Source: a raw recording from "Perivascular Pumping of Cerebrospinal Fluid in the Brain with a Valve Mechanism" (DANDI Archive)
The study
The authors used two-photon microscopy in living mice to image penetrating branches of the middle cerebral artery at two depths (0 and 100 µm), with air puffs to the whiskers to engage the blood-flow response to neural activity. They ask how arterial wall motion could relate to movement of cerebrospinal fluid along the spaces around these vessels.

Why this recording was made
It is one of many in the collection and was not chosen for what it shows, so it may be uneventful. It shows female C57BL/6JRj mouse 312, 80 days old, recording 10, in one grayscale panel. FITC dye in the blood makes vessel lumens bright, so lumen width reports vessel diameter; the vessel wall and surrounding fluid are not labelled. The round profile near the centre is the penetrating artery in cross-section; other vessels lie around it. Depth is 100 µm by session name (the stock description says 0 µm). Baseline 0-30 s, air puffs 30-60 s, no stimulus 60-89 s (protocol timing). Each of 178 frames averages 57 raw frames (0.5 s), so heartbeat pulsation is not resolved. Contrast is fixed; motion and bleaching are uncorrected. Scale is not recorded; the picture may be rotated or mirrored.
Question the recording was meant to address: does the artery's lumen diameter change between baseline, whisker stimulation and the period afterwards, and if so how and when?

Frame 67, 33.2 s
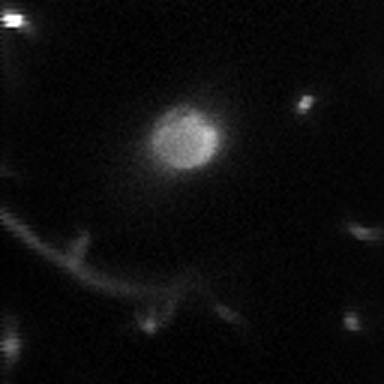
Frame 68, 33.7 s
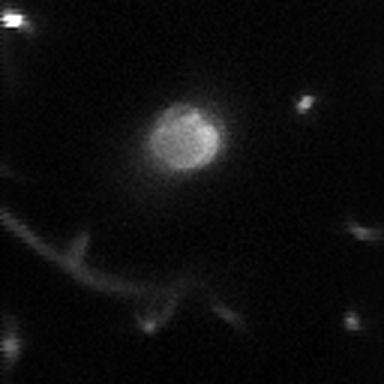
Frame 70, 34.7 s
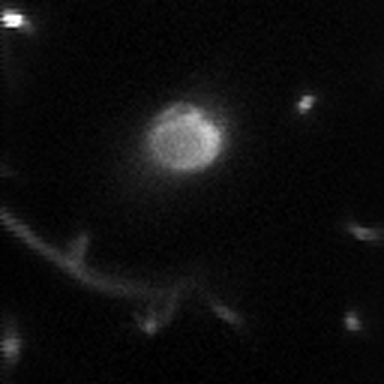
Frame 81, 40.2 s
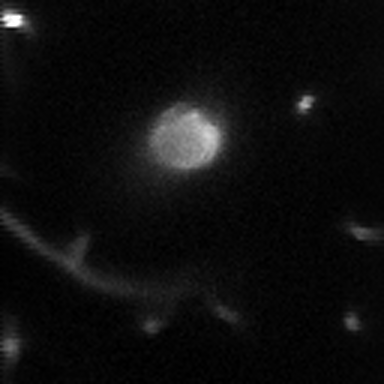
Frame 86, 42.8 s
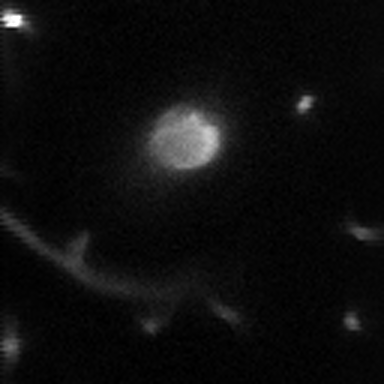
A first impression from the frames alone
Two separate dilations within one scheduled 30 s puff period, the later one larger. Seen: the lumen widens from about 33.2 s to about 13% above baseline at 35.7 s, returns to within about 1% at 48-51 s while puffs are still scheduled, then widens again from 52.3 s to about 15-16% at 54.3 s. Known: in other work, sustained whisker stimulation gave a rapid dilation followed by a progressively larger one, not a near-complete return in between. Inference: cortical drive may adapt and then be renewed by movement or arousal, the puffs may act as separate events, or the second dilation may be spontaneous and only coincide with the puffs. If the second is not evoked, averaging over the whole stimulation window would mix two causes and misstate how sustained the evoked wall motion is.

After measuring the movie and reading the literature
Brain artery widens twice during one whisker stimulus
During one scheduled 30-second run of air puffs to a mouse's whiskers, one brain artery widened by about 13%, returned almost to rest, then widened by about 16%; four of five other movies also show a second widening during the puffs, but only one of them returns to rest in between, and the cause was not tested.

The missing tests come first: there is no puff log, no recording without puffs, no behaviour, no calcium signal and only one trial of this artery. What causes the second dilation is untested.

What is seen is firm. The artery lies quiet for 32 s, opens by 13.3% (35.7 s), closes to within about 1% of rest at 48-52 s, and reopens by 16.2% (54.3 s), all within the scheduled puffs. Baseline scatter is 0.84%, and six of six threshold settings agree. Surrounding tissue moves at most 0.15 displayed pixels, frame differences do not rise before either event, and the lumen dims slightly as it widens. A single imaging plane averaged over 0.5 s cannot invent events lasting 10-20 s, though it can hide brief movement; the surroundings do lose a little correlation with baseline at the second event, so a small focus change is not fully excluded.

The two dilations look like one kind of event: maximum slopes of 9.5 and 10.3% per second, half-decays of 7.1 and 6.1 s, and growth mostly to the same side.

In the other movies, four of five show a second separate rise starting inside the puff period, and one is too noisy to judge. All five readable movies, counting this one, first rise at 32.2-32.7 s. But the full pattern is not general: a return to rest is seen in one of five others, a clearly larger later peak in two, and both together in none. Second onsets range from 42.3 to 52.3 s, so a single shared gap in the puffs cannot explain them, although a gap in this trial could.

Does the stimulus evoke the later rises? Leaving out the first response, six sizeable rises start at 36-60 s in 120 s of recording, against five in about 298 s elsewhere, including one before the puffs at 24.1 s, one at 2.0 s, two at 61.4 s and one at 75.8 s. A constant rate would give this about 6% of the time (my calculation). That is suggestive, not proof. I favour stimulus-promoted pulsed dilation at about 45%; renewed movement or arousal, and spontaneous coincidence, remain open at about 20% each. The reader's caution about averaging holds whichever is right.

The source papers could not be opened. The nearest paper read reports an early and a larger late phase to 30 s of whisker puffs, climbing rather than returning. Vasomotion linked to stimulation is known in cat thalamus and near 0.1 Hz along the rat MCA without it. What is left as new is a clear single-trial case with a near-complete return, of modest interest as input to models of perivascular pumping.

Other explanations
1. Renewed drive from movement, whisking or arousal, about 23%. For: irregular intervals; running at stimulus onset and offset in awake mice (PMC9780254); in mice 314 and 313 the surroundings shift by up to about 0.5-0.7 px with the dilations, although tissue pushed by the artery would do the same. Against: no image displacement before 52.3 s here, a weak test after 0.5 s averaging; anaesthetic state unknown.
2. Spontaneous dilation coinciding with the puffs, about 20%. For: rises at 24.1 s (other4), 2.0 s (other6) and 75.8 s (other2); the strict count is only suggestive. Against: largest 2-s rise in this movie's baseline (3-27 s) was 1.9%, against 8.8 and 11.9% for the events; but 30 s of baseline is short.
3. Puffs interrupted/restarted or given as trains, about 9%. For: only protocol times exist. Against: second onsets differ (42.3, 42.3, 46.3, 49.6, 52.3 s), which rules out one gap common to all movies, not a gap in this trial. The two rises at 61.4 s could be offset responses.
4. Focus shift, drift or threshold artefact, about 2%: see observation.
5. Early and late phases of sustained hyperaemia as in PMC9780254, about 1%: there diameter climbs; here it returns to about 1%.

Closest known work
Nearest opened: PMC9780254 (passages read). Awake mice, 30 s air-puff whisker stimulation, penetrating arterioles: dilation peaks within 5 s, then grows progressively ('bimodal'); smooth-muscle Ca2+ drops at about 2.5 s and 20-30 s. Same: stimulus length, vessel type, a later larger phase. Left as new: a near-complete return between two discrete dilations in a single trial here, and separate later rises in four other movies; the averages described there do not rule out such single trials.
PMC3235153 (passages read): cat visual thalamus; abstract says maintained stimulation evokes about 30 s of vasomotion in some quiet periods; the result text describes about 40 s after the stimulus ended. Differs: oxyhaemoglobin, species, region, mainly post-stimulus.
PMC12715225 (passages read): spontaneous vasomotion near 0.1 Hz along the MCA of anaesthetised rats.
PMC7758506 (passages read): hyperaemia onset 1-3 s after whisker stimulation, compatible with the 2-2.5 s lag here.
PMC12567072 (passages read): modelling; treats functional hyperaemia as about 0.1 Hz wall motion.
PMC12604857 and PMC7441569 (passages read): 5-s vibrissa stimulation, and hyperaemia-driven fluid exchange; no repeated dilations in those passages.
PMC11023696 (not opened; abstract): vasomotion locked to a rhythmic visual stimulus.

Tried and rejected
Drift, brightness, saturation, repeated frames and threshold choice: none produces the two peaks. A pause common to all movies: second onsets differ. First segmentation seed lay near the artery's edge (main row of 15); redone in checks. Exponential fit of the first decay was ill-conditioned; half-decay reported instead. My first event-rate comparison (8 against 2, about 0.3%) used a window set after seeing the data; replaced by the protocol window (6 against 5, about 6%). Dimming of a small vessel after 40 s does not track the dilations. Mouse 315 left out of counts because its baseline noise exceeds the event threshold.

